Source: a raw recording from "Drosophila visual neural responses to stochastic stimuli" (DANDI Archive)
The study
The authors alter ion channel expression in single neuron types of the fly's motion-detection circuit and ask how the timing of excitatory and inhibitory inputs sets the speed tuning of motion detection. The direction-selective T4 cells (light edges) receive excitation from Mi1 and Tm3 and inhibition from Mi4 and the amacrine cell CT1.

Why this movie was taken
It is one of many recordings, here from a female control fly with no manipulation listed (Mi1_GC6f); other flies in the set carry altered potassium channels in Mi1. Mi1 neurons in the optic lobe of the living fly express GCaMP6f (brighter when calcium rises), imaged by two-photon at 930 nm. One grey panel, fixed contrast, lightly smoothed. The clip is an excerpt (raw frames 2897-3676 of 11577), 4 raw frames averaged per movie frame, about 0.31 s apart, for about 60 s, assuming 13 Hz (the series header says 3 Hz, taken to be an error). Averaging hides faster changes. The session used visual stimuli, but which were shown during this clip, and when, is not stored. Scale and orientation are unknown. The frames appear already motion-corrected, so jumps or black margins may occur; uniform flicker or horizontal stripes are probably stray stimulus light.

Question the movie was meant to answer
How does calcium in unmanipulated Mi1 neurons behave over time during a visual stimulation session, and does it differ between places in the field?

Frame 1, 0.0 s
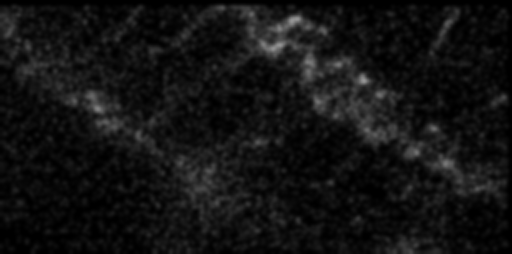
Mi1 neurons carry brightness-increase signals into the fly's motion circuit, and here their processes hold calcium at a low, uneven level. From other work, each medulla column, serving one point in visual space, has one Mi1. Light lowers glutamate release from the lamina neuron L1, and Mi1 calcium rises. Glutamate- and GABA-gated chloride channels both help make this inversion; because medulla neurons below L1 withstand losing the glutamate channel in their own cell type alone, it is probably shared among several synapses (PMC6845231). Mi1 terminals then release acetylcholine onto T4 dendrites in layer M10. Potassium channels help set how fast Mi1 voltage rises and recovers, so this unmanipulated fly gives the baseline for flies with altered channels.

The arbors form two roughly parallel bands, probably different medulla layers where Mi1 branches (M1, M5 and M9/10), though without orientation I cannot say which is which. One band is brighter and divided into clumps and paired edges, as expected of repeated columnar arbors; the other is fainter and more diffuse. Thin strands beside and between them are probably Mi1 neurites.

A few compact spots in the close-up outshine their neighbours. They could be more active columns, but GCaMP6f expression, arbor density and focal depth also set brightness, so one frame cannot separate activity from structure. Changes over time at the same arbor will be the test.

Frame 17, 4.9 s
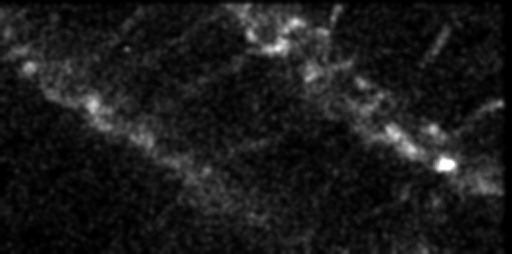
Calcium in Mi1 arbors probably rises together in both layers at the end of this interval, with a few neighbouring sites gaining most. Both bands dim by about 1.5-2.5 s, recover partly around 3.4 s and dim again at 4.0 s. At 4.3 s both jump, slip back a little at 4.6 s, and by 4.9 s each is about 2-2.5 times as bright as at 4.0 s. One compact site in the clumped band, about threefold brighter, now far outshines its neighbours. The same sites were visible but weak before, so fixed differences in expression or arbor density cannot explain the jump.

A rise within about 0.9 s fits GCaMP6f reporting depolarization and calcium entry. A widespread brightness increase that relieves Mi1 of inhibition would raise many columns at once, and the local peak would fit some columns being driven harder, but the stimulus timing is unknown. The thin neurites brighten too, probably because calcium also rises along them, though tissue shifting through focus may contribute. Whether the hot site decays in place will help separate these.

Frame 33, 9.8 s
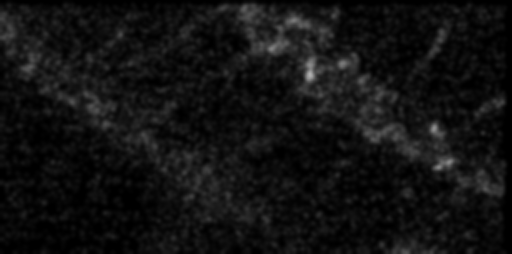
Calcium in Mi1 arbors stays high in both layers for about 4 s, waxing and waning, and different sites peak at different times. The hot site fades in place by 5.8 s, recovers through 7.1 s, then weakens. The arbors at the far end of the clumped band climb steadily and are strongest at 7.1 s, while a site between the two peaks only at 8.3 s. That order does not follow the band, so it is not a simple wave passing along it; columns probably receive different brightness histories from their own points in space.

Both bands also brighten together at 7.1 and 8.3 s. After 8.3 s they fall in steps, with a partial rebound at 9.2 s, and are dimmest at 9.8 s, when the middle site still stands out. That fall fits inhibition of Mi1 returning, potassium currents helping repolarize it and calcium being cleared. Neurites brighten at 7.1 and 8.3 s too, in step with the arbors, as calcium spreading along the same cells would produce; a focus shift could add to this, but explains less well why the strongest site changes.

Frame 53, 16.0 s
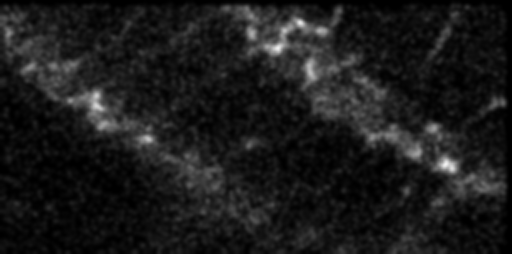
Calcium in Mi1 stays low for about 4 s, then probably rises together in steps across many columns and both layers. The site that led at 9.8 s fades by 10.8 s, and both bands stay dim through 13.8 s apart from a faint shared flicker at 13.2 s. One compact site farther along the clumped band strengthens first, at 13.8 s, and one movie frame later, at 14.2 s, both bands brighten by about three-quarters. Its column was probably driven slightly earlier or harder. The arbors sag until 15.1 s, then brighten again and more strongly from 15.4 to 16.0 s, while the gaps between the bands stay dark, which argues against stray light.

A brightness increase covering many columns would do this, by relieving Mi1 of inhibition across them. Joint brightening of the bands is expected if the same Mi1 cells branch in both layers and depolarization spreads along their neurites, which brighten with the arbors.

The fainter band, at first diffuse, now shows compact sites too, probably also columnar arbors.

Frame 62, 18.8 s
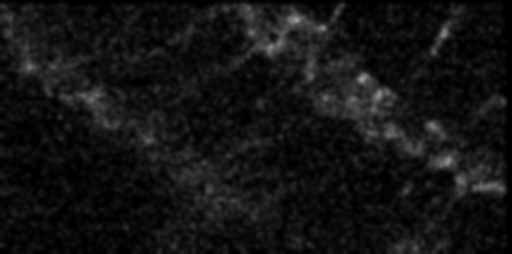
Mi1 neurons probably go through another calcium rise and fall shared across columns, with one site leading it. Both bands dim by 16.6 s and partly recover by 16.9 s. At 17.2 s one compact site toward the far end of the clumped band flares while its neighbours change little, so its column was probably driven first or hardest. By 17.8 s both bands are about three times their resting brightness, and the arbors at the opposite end of the clumped band, which rise later, have caught up with the leading site. This again fits columns receiving different local brightness changes on top of a shared one.

Most of the signal is gone by 18.5 s, a fall within about 0.7 s that fits returning inhibition, repolarization and calcium clearance. At 18.8 s the fainter band dims slightly further while a few mid-band sites and one neurite stand out more. Uniform loss of focus would not do this, but a small tilt or depth shift could, so I would not read those late differences as activity alone.

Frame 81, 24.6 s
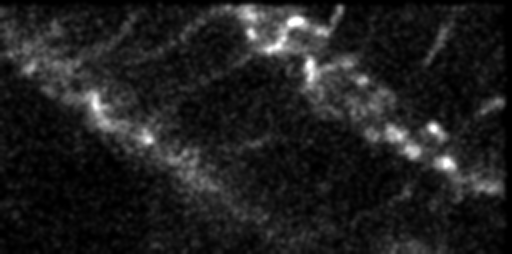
Mi1 neurons stay at low calcium for about 4 s and then probably depolarize together across many columns. Both bands fade by 20.6 s and remain weak through 22.8 s, apart from a few faint compact sites that could hold more indicator or more resting calcium. A small shared flicker comes at 23.1 s; arbors in both layers then climb from 23.7 s and brighten sharply by 24.6 s, to about three times their resting level, most of the rise taking under 1 s. This resembles the quiet spell and joint rise that began near 14 s, and again fits a widespread brightness increase that relieves Mi1 of inhibition.

The rise is uneven: arbors at both ends of the clumped band and two sites in the fainter band become very bright, while the middle stretch, relatively strong at 18.8 s, gains less. Its columns were probably driven more weakly this time. Neurites brighten too, by calcium spreading along them or by better focus; focus alone would less easily explain so large a rise in both bands.

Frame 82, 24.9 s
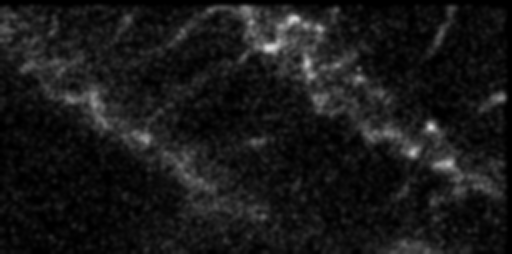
Mi1 arbors lose about 40% of their signal within a single movie frame, about 0.3 s, in both layers alike, so calcium is probably falling across many columns at once. The brightest sites, at both ends of the clumped band and the two in the fainter band, lose most, yet most stay above their neighbours; weaker stretches fall less. Returning inhibition, potassium currents and calcium clearance could do this. More than half of the signal above rest goes, a half-time near 0.25 s, which GCaMP6f can follow: its own calcium-release half-time is about 0.29 s at 20 °C and 0.06 s at 37 °C in vitro (PMC5138832).

A small depth shift may add to it. A patch on the inner edge of the clumped band's middle stretch holds its brightness and so becomes clearer as the arbors around it dim, and some crossing neurites change little while others fade. Because both layers shrink by nearly the same fraction and most arbors keep their places, shared calcium decay explains the drop better than tissue moving through focus, but one frame cannot settle it or show whether the active spell is over.

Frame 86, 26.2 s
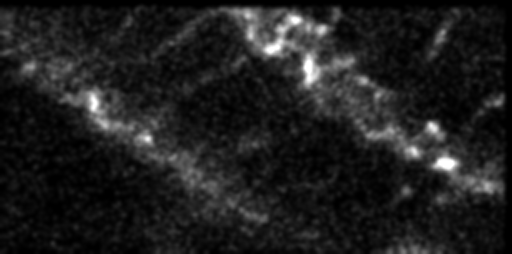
Mi1 calcium probably climbs again, but different arbors join at different times. A compact site near one end of the clumped band leads, strengthening from 25.2 s while most arbors are dim. An upright arbor nearer the other end jumps between 25.5 and 25.8 s. Arbors at that end, and one site in the fainter band, gain most by 26.2 s. Columns receiving brightness increases at slightly different moments, each relieved of inhibition in turn, would produce this staggering. The stretch beyond the upright arbor and much of the fainter band stay comparatively weak, so the drive is again uneven.

The upright arbor changes outline before it flares, so depth may contribute, but its rise in place while nearby arbors gain less favours calcium. The patch that appeared at 24.9 s is weaker again by 25.2 s, as a brief depth shift or a short-lived local signal would produce. The dip at 24.9 s was therefore a lull within a longer active spell.

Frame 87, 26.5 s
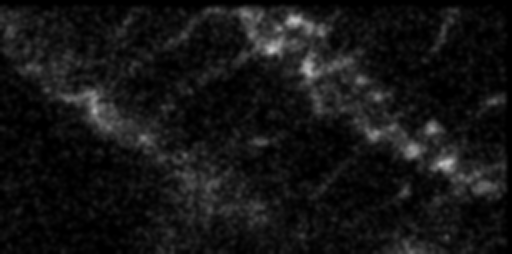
Mi1 arbors lose about 40% of their signal in both layers in a single step of about 0.3 s, so shared calcium is probably falling again. The upright arbor, the brightest compact site and two sites in the fainter band lose about half; weaker arbors dim as well, by roughly a third on average, including the middle stretch. Such a proportional loss is what returning inhibition, repolarization and calcium clearance would produce across columns that had been active together. About 60% of the signal above rest goes, which is fast but within what GCaMP6f has been measured to follow.

A small depth shift may add to it. The upright arbor changes shape and a faint process now shows below it, a thin neurite appears in the space between the bands, and the far stretch of the fainter band blurs. Those are local changes, while almost every arbor dims together, so falling calcium is the simpler main cause. If the arbors stay dim once their outlines return, a lasting decay becomes more likely.

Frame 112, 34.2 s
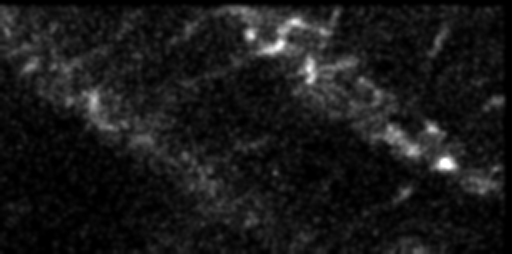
Mi1 neurons finish one shared calcium rise, stay low for about 4 s, then probably depolarize together again. Both bands drop further at 26.8 s, rebound at 27.1 s and are still bright at 28.0 s, so the dip at 26.5 s was not the start of a lasting decay. They fade by 28.9 s, apart from a weak shared flicker near 29.5 s, and are dimmest around 31.7 s. A neurite beside the clumped band stays visible through most of this, so lost focus alone is unlikely; renewed inhibition and calcium clearance fit better.

The upright arbor and a mid-band site recover slightly by 32.9 s. At 33.5 s both layers jump together, each roughly doubling within about 0.6 s, and the fainter band regains its level of 27.7 s. By 34.2 s it has slipped back a little, while the upright arbor and a compact site toward the opposite end of the clumped band brighten further and the middle stretch gains less, much as at 24.6 s. Those columns may be driven harder or longer each time, or simply hold more indicator.

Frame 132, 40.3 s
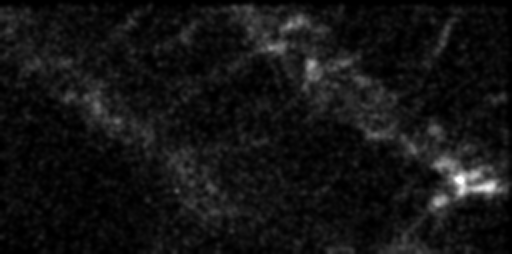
Mi1 neurons go through another calcium rise shared by both layers, and then one small group of processes lights up almost alone. Arbors are dim at 36.3 s, bright from 36.6 s, brightest at 37.2-37.5 s, still fairly bright at 38.2 s and dim again by 39.1 s. The compact site near the clumped band's far end brightens and fades in place, which favours calcium over focus. The fainter band and the neurites running between the bands join in proportion, as expected if the same Mi1 cells supply both layers.

Between 39.7 and 40.0 s a branched arbor just beyond that site flares, with a thin process below it, and by 40.3 s it is the brightest structure. The upright arbor and its neighbours flicker at 40.0 s but fade again, and most of both bands stays dim. This could be one or two Mi1 cells receiving a local brightness increase or being active on their own. The arbor fills the outline of a fainter patch seen there before, and the rest of the field keeps its pattern, so calcium rising in place is more likely than a depth shift.

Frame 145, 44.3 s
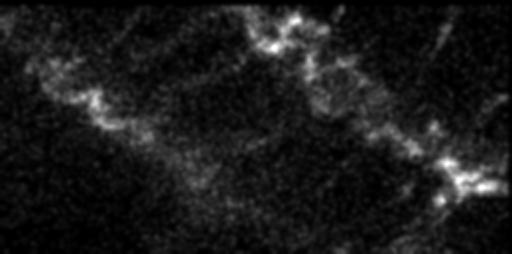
Mi1 neurons stay at low calcium for about 3 s, then probably depolarize together in many columns again, while the branched arbor at the clumped band's far end follows its own course. Most arbors are dimmest near 41.5 s, flicker weakly at 41.8 s, recover modestly by 43.1 s and brighten sharply in both layers between 43.7 and 44.3 s. Such joint rises after quiet spells have now begun near 4, 14, 24, 33.5 and 44 s, about 10 s apart, which suggests a repeating stimulus drives widespread relief of Mi1's inhibition, though its timing is not stored.

The far arbor remains bright throughout, is strongest near 43.1 s and gains nothing from the joint rise. A flare lasting over 4 s in place, while the arbors around it are quiet, points to sustained calcium in one or two cells; denser labelling alone would not explain why it was faint before 40 s.

At 44.3 s the middle stretch again gains less, its processes faintly outlining a darker centre, possibly one column's border.

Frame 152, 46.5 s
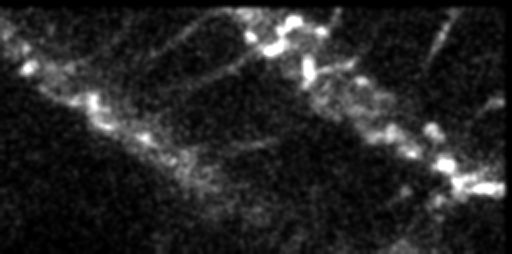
Mi1 neurons go through a brief calcium fall and then probably a stronger shared rise. Both bands dim to a low at 45.2 s, with the upright arbor almost lost, recover by 45.5 s, slacken slightly until 46.2 s and brighten by about half again at 46.5 s, the highest level so far. The upright arbor, its side branch and the arbors at both ends of the clumped band gain strongly. A compact site near the outer end of the fainter band strengthens from 45.8 s, so it may join on its own schedule.

Earlier active spells, starting near 4, 14, 24 and 33.5 s, also held more than one rise, so the quiet spells probably separate bouts of repeated brightness changes, each relieving Mi1's inhibition.

Neurites crossing between the bands brighten too, probably by calcium spreading along them; because both layers and neurites grow together, the last 0.3 s jump is probably mostly calcium, though better focus may add to it.

The far branched arbor now dims and recovers with its neighbours, so it is less independent than I suggested.

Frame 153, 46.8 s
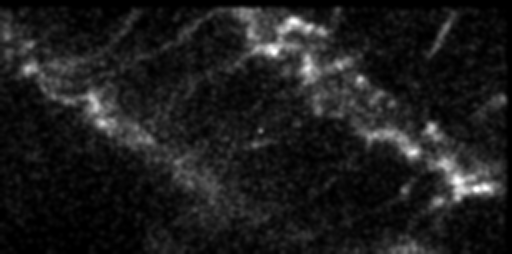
Mi1 arbors lose about a third of their signal in both layers in 0.3 s, so shared calcium is probably falling after the peak at 46.5 s. The upright arbor and one compact site just before the far branched arbor dim most, by about 40%; the branched arbor's outer arm falls as much, while its inner part and the upright arbor's side branch lose little. About 60% of the signal above rest remains, a decay GCaMP6f can follow, and it fits returning inhibition, repolarization and calcium clearance.

Some outlines change as well. The upright arbor broadens, the middle stretch's lower edge becomes a continuous strand, and curved neurites emerge beside the fainter band's outer end. A small depth shift may therefore add to the drop. But the two layers and the neurites crossing between them shrink by similar amounts, which shared calcium decay explains more simply, so the 46.5 s peak was probably a real one.

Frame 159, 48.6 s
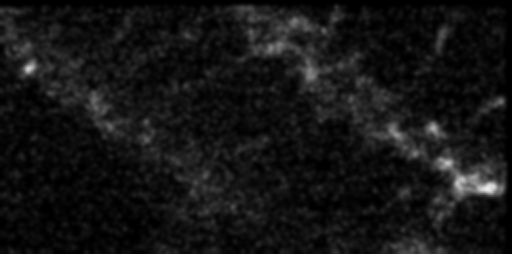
Mi1 neurons hold their shared calcium rise for about another second, then probably drop together toward rest. Arbors slacken a little at 47.4 s and brighten again in both layers by 47.7 s, so the loss at 46.8 s was a dip within the bout, not its end. The upright arbor and the compact site just before the far branched arbor are strongest at 47.7-48.0 s. About half of the signal above rest then goes by 48.3 s, and most of it by 48.6 s.

The upright arbor and the arbors beside it keep much of their outline between 48.0 and 48.3 s while fading, which favours falling calcium over lost focus: inhibition of Mi1 returning, potassium currents repolarizing it, and calcium being cleared.

The decay is uneven. The far branched arbor stays bright, as it did after 40.3 s, probably through lingering calcium. A compact site at the fainter band's outer end stands out at 48.6 s as its neighbours dim, perhaps a locally driven column, though a small depth shift could also expose it.

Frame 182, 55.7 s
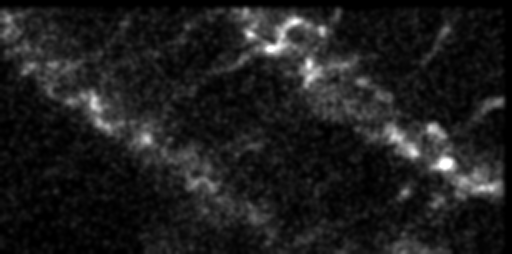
Mi1 neurons stay at low calcium for about 4 s, then probably depolarize together again across columns and layers. Both bands are faint from 49.8 to 53.2 s, jump at 53.8 s, hold near that level for about 1 s and then climb further to 55.7 s. With joint rises that began near 4, 14, 24, 33.5 and 44 s, this makes six spaced about 10 s apart, strengthening the case for a repeating stimulus that relieves Mi1's inhibition.

The compact site just before the far branched arbor leads, already well above its quiet level at 53.5 s, and becomes the brightest by 55.7 s while holding its place, which favours calcium. The fainter band's outer site instead is strong from 54.5 to 55.1 s and weaker by 55.7 s, perhaps through different local drive or depth. Curled processes and neurites brighten too, in step with the arbors.

The far branched arbor fades between 49.5 and 50.5 s, about 1.5 s after its neighbours, and only partly recovers. It was thus bright for about 10 s, and dense labelling alone cannot explain that; slowly clearing or prolonged calcium in one or two cells fits better.

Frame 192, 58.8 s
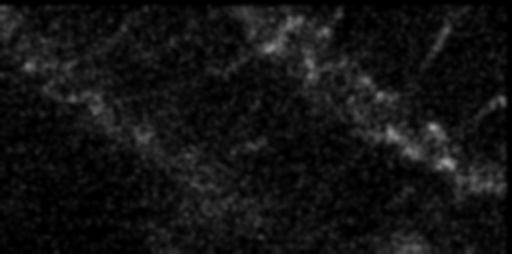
Mi1 neurons hold their shared calcium rise for about 2.5 s, then probably fall together toward rest. Both layers climb to a maximum at 56.6 s and stay bright until 58.2 s, apart from a lull of about a quarter at 57.2-57.5 s. At 56.3 and 57.2 s a patch on the inner edge of the clumped band's middle stretch strengthens while the upright arbor dims, so a brief depth shift or separate local drive may add to the shared change.

The drop between 58.2 and 58.8 s is different. The upright arbor, its side branch and the curled processes fade in place, and the neurite outside the clumped band stays visible, which favours real calcium decay: inhibition of Mi1 returning, repolarization and calcium clearance. The bout lasted almost 5 s, like the one ending near 48 s, as a repeating stimulus would produce.

The compact site before the far branched arbor and its neighbours keep more signal than the rest. The middle stretch fills in from 56.6 s, so its columns are not always weakly driven, as earlier rises suggested.

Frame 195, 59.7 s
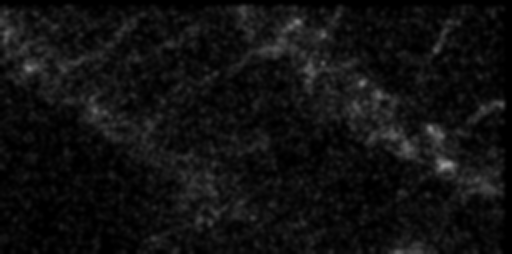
Mi1 neurons continue the fall that began after 58.2 s, now more slowly, and most arbors in both layers settle close to the low level seen in earlier quiet spells. The upright arbor fades in place and the fainter band weakens by 59.7 s. A steep loss followed by a slower tail is what renewed inhibition and repolarization, then residual calcium clearance and GCaMP6f unbinding, would produce.

The curled processes interrupt this by brightening a little at 59.1-59.4 s, but their outlines change at the same time and they are faint by 59.7 s. One thin neurite near the fainter band's outer end becomes slightly clearer as the arbors dim, while others crossing between the bands do not, so a small depth shift may contribute, and I would not call the flicker a new response.

The compact site before the far branched arbor still stands out. Since it also led the last rise, its column may be driven harder or clear calcium more slowly, though denser labelling would also keep it bright at rest.

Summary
Mi1 neurons pass brightness increases to T4. From other work, light lowers glutamate release from L1 and Mi1 calcium rises; glutamate- and GABA-gated chloride channels both contribute to that inversion (PMC6845231), and Mi1 terminals release acetylcholine. Here calcium in Mi1 arbors probably alternated between quiet spells of about 4-5 s and active bouts of about 4.5-5 s. Both bands, probably two medulla layers, began rising together near 4.3, 14.2, 24.0, 33.5, 44 and 53.8 s, so bouts recurred about every 10 s. In each they reached about three times their resting brightness or more. Within bouts the shared signal dipped and returned, sometimes losing half its excess over rest in about 0.3 s (24.9, 26.5 s). Nearly all arbors took part, so most of this is probably calcium, although small outline changes show that depth shifts may add to it. At the ends of bouts (48.3, 58.8 s) arbors faded in place, as renewed inhibition, repolarization and calcium clearance would produce. Individual sites led (13.8, 17.2 s) or lagged, and one branched arbor stayed bright for about 10 s.

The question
The movie answers it largely, as far as description goes. Mi1 calcium is low at rest and rises in recurring bouts shared across columns, layers and connecting neurites: compare the quiet frames at 0.0 and 59.7 s with 34.2 and 46.8 s. The two bands rise in proportion, each about 2.5-fold between quiet and active periods, and their signals track each other closely (correlation 0.97). Places also differ: one compact site dominates at 34.2 s, the far branched arbor from 40 to 50 s, and the clumped band's middle stretch often gains less. Changes of rank between sites cannot come from fixed labelling alone. The movie cannot show which stimulus drove the bouts, whether local differences reflect receptive fields, or how fast Mi1 really responds, because stimulus times are missing and frames are averaged. One control fly says nothing about altered channels.

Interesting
1. Shared bouts recur about every 10 s. A repeating stimulus is the likeliest cause: in another control fly Mi1 calcium switched in near-square 4 s cycles that then stopped, so no fixed Mi1 rhythm explains both. A movement or internal rhythm is not excluded. I am sure of the recurrence, fairly sure of the cause. Test: align with the stimulus log, record in darkness, and co-express a calcium-insensitive red marker.

2. The far branched arbor brightens at 40.0 s, stays bright through one whole quiet spell and bout, and fades by 50.5 s, while the rest of the field keeps its pattern. One or two cells may receive sustained drive, be active on their own or clear calcium slowly; a local depth shift is less likely. Confidence is moderate. Test: volumetric imaging with single-column flashes, and repeated imaging of the same cell in darkness.

3. Thin neurites between and beside the bands about double in brightness in bouts, in step with both layers. Mi1 signals may spread along the whole cell rather than being set layer by layer. Out-of-focus light and the 0.3 s averaging could hide differences between layers. Confidence is moderate. Test: label single Mi1 cells, image all their layers at once and fast with calcium and voltage indicators, and compare flies with altered potassium channels.

